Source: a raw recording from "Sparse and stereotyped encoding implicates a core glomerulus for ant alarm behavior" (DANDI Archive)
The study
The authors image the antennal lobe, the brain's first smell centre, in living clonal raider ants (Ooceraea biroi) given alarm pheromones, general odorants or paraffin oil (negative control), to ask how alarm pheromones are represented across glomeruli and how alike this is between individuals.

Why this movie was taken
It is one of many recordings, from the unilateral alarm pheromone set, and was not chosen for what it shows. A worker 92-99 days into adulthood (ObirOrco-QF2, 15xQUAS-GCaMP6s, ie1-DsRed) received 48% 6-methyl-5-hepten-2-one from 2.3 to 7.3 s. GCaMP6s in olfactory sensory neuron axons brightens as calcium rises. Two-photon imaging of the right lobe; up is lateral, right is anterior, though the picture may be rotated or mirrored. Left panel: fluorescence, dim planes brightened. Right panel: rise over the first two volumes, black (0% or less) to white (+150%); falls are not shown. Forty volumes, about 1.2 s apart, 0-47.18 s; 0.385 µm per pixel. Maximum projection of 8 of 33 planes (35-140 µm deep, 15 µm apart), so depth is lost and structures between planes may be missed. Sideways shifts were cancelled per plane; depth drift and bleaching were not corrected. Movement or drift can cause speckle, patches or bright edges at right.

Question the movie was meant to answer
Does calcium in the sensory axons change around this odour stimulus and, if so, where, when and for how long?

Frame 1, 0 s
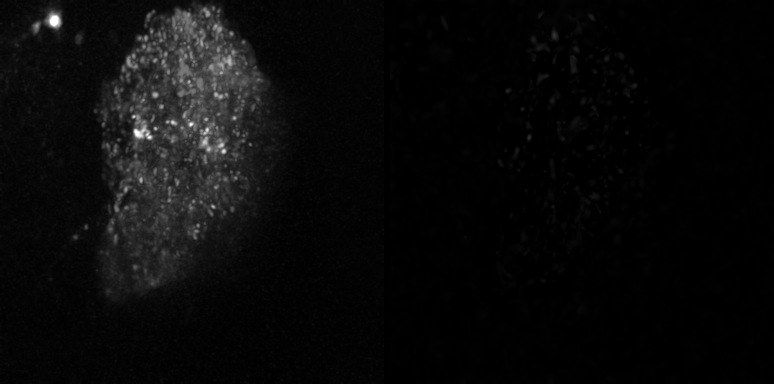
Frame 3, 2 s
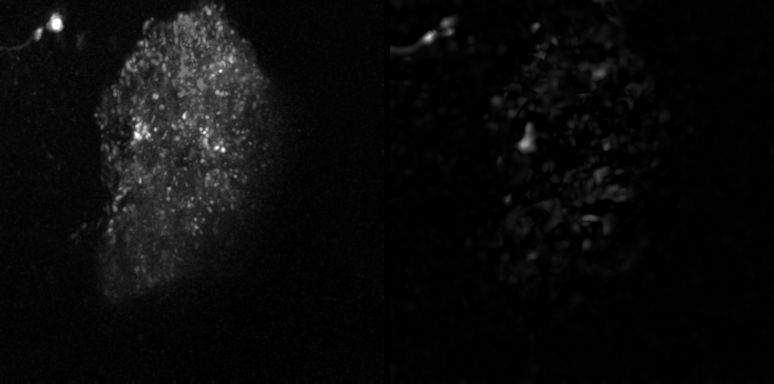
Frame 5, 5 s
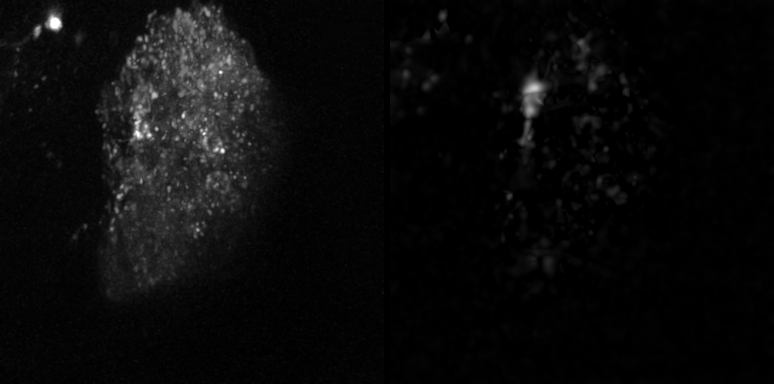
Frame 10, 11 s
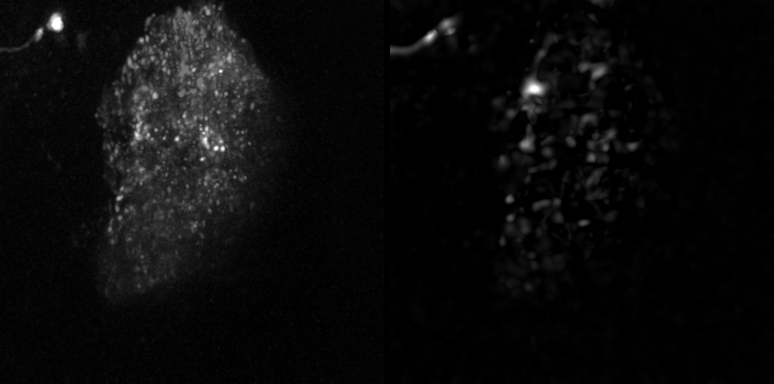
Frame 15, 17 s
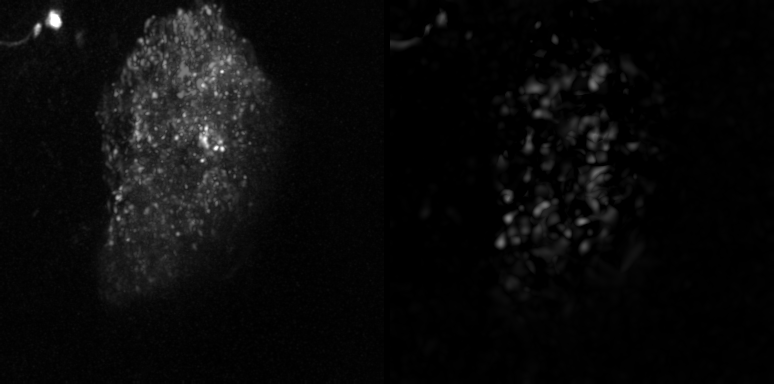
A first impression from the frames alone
Ketone input appears confined to one compact site of about one or two glomeruli. Seen: a faint rise at 4 s becomes a compact rise at 5 s, saturates the map at 6-7 s and fades to a weak patch by 17 s; by the earlier notes, fluorescence rises there too. No other site has this smooth onset, fixed outline and time course. Established: receptor-specific axons generally converge on glomeruli. Inference: even at a high ketone concentration, detectable Orco input in the sampled planes is very sparse, so the alarm message could rest on very few glomeruli. Gaps between planes and drift could hide others.

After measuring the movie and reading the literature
An alarm scent quickly lights one tiny spot
In one ant, an alarm scent quickly lit up one tiny patch of the brain's first smell centre in both trials, but no such early patch was seen in three other ants, and in one trial a second patch lit up after the scent ended.

Two limits come first. No paraffin oil trial was available, so a response to the air pulse is not excluded; and 25 of 33 planes are missing, so depth drift cannot be corrected or glomeruli counted. The claim below concerns one ant.

In that ant, 6-methyl-5-hepten-2-one is followed within about 2-3 s by a compact calcium rise near one edge of the antennal lobe, in 2 of 2 ketone trials. In the movie under test it climbs from 8% to 127% between frames 3 and 6 and is down to 24% by frame 21; the fluorescence panel agrees. None of 1,079 discs elsewhere in the lobe reached it in frames 5-9, in either panel; in the repeat, none of 1,188 did. Positions overlap (Jaccard 0.62). The patch is about 8 µm across at 40% of peak, plausibly one or two glomeruli. Its outline is not fixed: it shrinks and its lower part fades first.

The same ant's 4-methyl-3-heptanone trial lights an overlapping place, which instead stays bright to the end, and a second, transient site. Whether the odours share a glomerulus is hidden by the projection. In 3 of 3 other ants no comparable early site appears. One had only 3% odour and moved, and a site can fall between planes, but this gives no support for generality.

Is the ketone confined to one site? During the odour, in the planes sampled, yes: nothing else comes close. Afterwards, the repeat shows a second compact patch rising from about 9.7 s and still at 100% at the end, far above every null disc, when the image again matches its start (0.94). That recovery argues against drift, but the patch's trace follows image dissimilarity overall (r = -0.64), I chose it after looking, and in the movie under test the nearby cluster is only marginal (12 and 5 of 1,079 null discs do as well). Late patches in other ants cannot be told from drift (r = -0.73 to -0.85). So a slow second input is likelier than not in the repeat, about 55%, and unestablished otherwise.

Maximum projection could merge neighbours, hide others and split one glomerulus in two; the two-volume baseline and clipping affect size of rise. They do not readily produce A's repeated, odour-timed rise in both panels.

Sparse alarm coding is the headline of the source study, judging by its title; the paper itself could not be opened. The nearest paper I opened, PMC11265976, reports sparse responses to related compounds in the same ant line. What remains is this ketone's particular site and a candidate late one, either of which the source may already show. The finding is real but ordinary.

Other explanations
1. Depth drift or movement. For A: uncorrected in depth, two-volume baseline, r = 0.46 with image similarity in this movie. Against: smooth rise, nulls flat, same place and onset in the repeat with r = 0.01. About 8% for A. For late sites: r = -0.64, -0.75, -0.73 and -0.85 in the four other ketone movies, i.e. they brighten as the image drifts; about 35% for the repeat's late site, and not separable from drift in the other three.
2. Response to the air or valve pulse, or to paraffin oil. Not testable here. Absence of A in 3 other ants is weakly against, since positions were not matched. About 12%.
3. Ketone input truly confined to A in the sampled planes. For: only A stands out during the odour, and the later cluster in this movie is marginal. Against: the repeat's late site. About 30%.
4. One versus two neighbouring glomeruli. The different decay of upper and lower parts favours two, but one glomerulus cut by two planes would look the same. About 50:50.
5. Many responding glomeruli between the 8 planes shown or below detection. Cannot be excluded. About 20%.
6. Individual difference, dose, or the site falling between planes explains its absence in other ants. Untested.

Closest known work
PMC11265976 (opened) is the nearest: same ant line, indicator, approach and group. Alarm pheromone responses are sparse; only a small fraction of about 500 glomeruli respond, planes typically contain two or fewer responding glomeruli, six focal glomeruli. Differs: it imaged 4-methyl-3-heptanone and 4-methyl-3-heptanol, not this ketone, and compares ages. Left over as possibly new: this ketone's fast site, and one candidate late site; both may be in the unread source.
PMC10334690 (source; could not be opened): same data; sparse, stereotyped coding in the title.
PMC9941220 (opened): alarm pheromone behaviour and chemistry; no imaging in the passages read.
PMC2841603 (search opening only): calcium imaging of general odour maps in Camponotus fellah.
PMC5244376 (search opening only): a single glomerulus for an aversive odour in zebrafish; same idea, different animal.

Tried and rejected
Saturation or display scaling as the cause: rejected, the left panel agrees. Repeated or spliced frames: none. Sideways drift: small. My first null discs included A itself, so I repeated the test with A and candidate late sites masked out. Late sites in other ants as a replicate: withdrawn. In two 48% ants they begin around frames 8-10, but track falling image similarity (r = -0.75, -0.73), and one is only +17% in the left panel, where 101 of 1,247 null discs do as well. The 3% movie is dominated by movement (115% to 0% between frames 5 and 6). The late rise at y 182, x 204 in this movie: not counted, it grows with speckle. One shared glomerulus for both ketones: left open; masks overlap (Jaccard 0.66) but depth is lost, and A stays at 157% to the end with 4-methyl-3-heptanone, unlike here. Open copies of the source paper: not found.

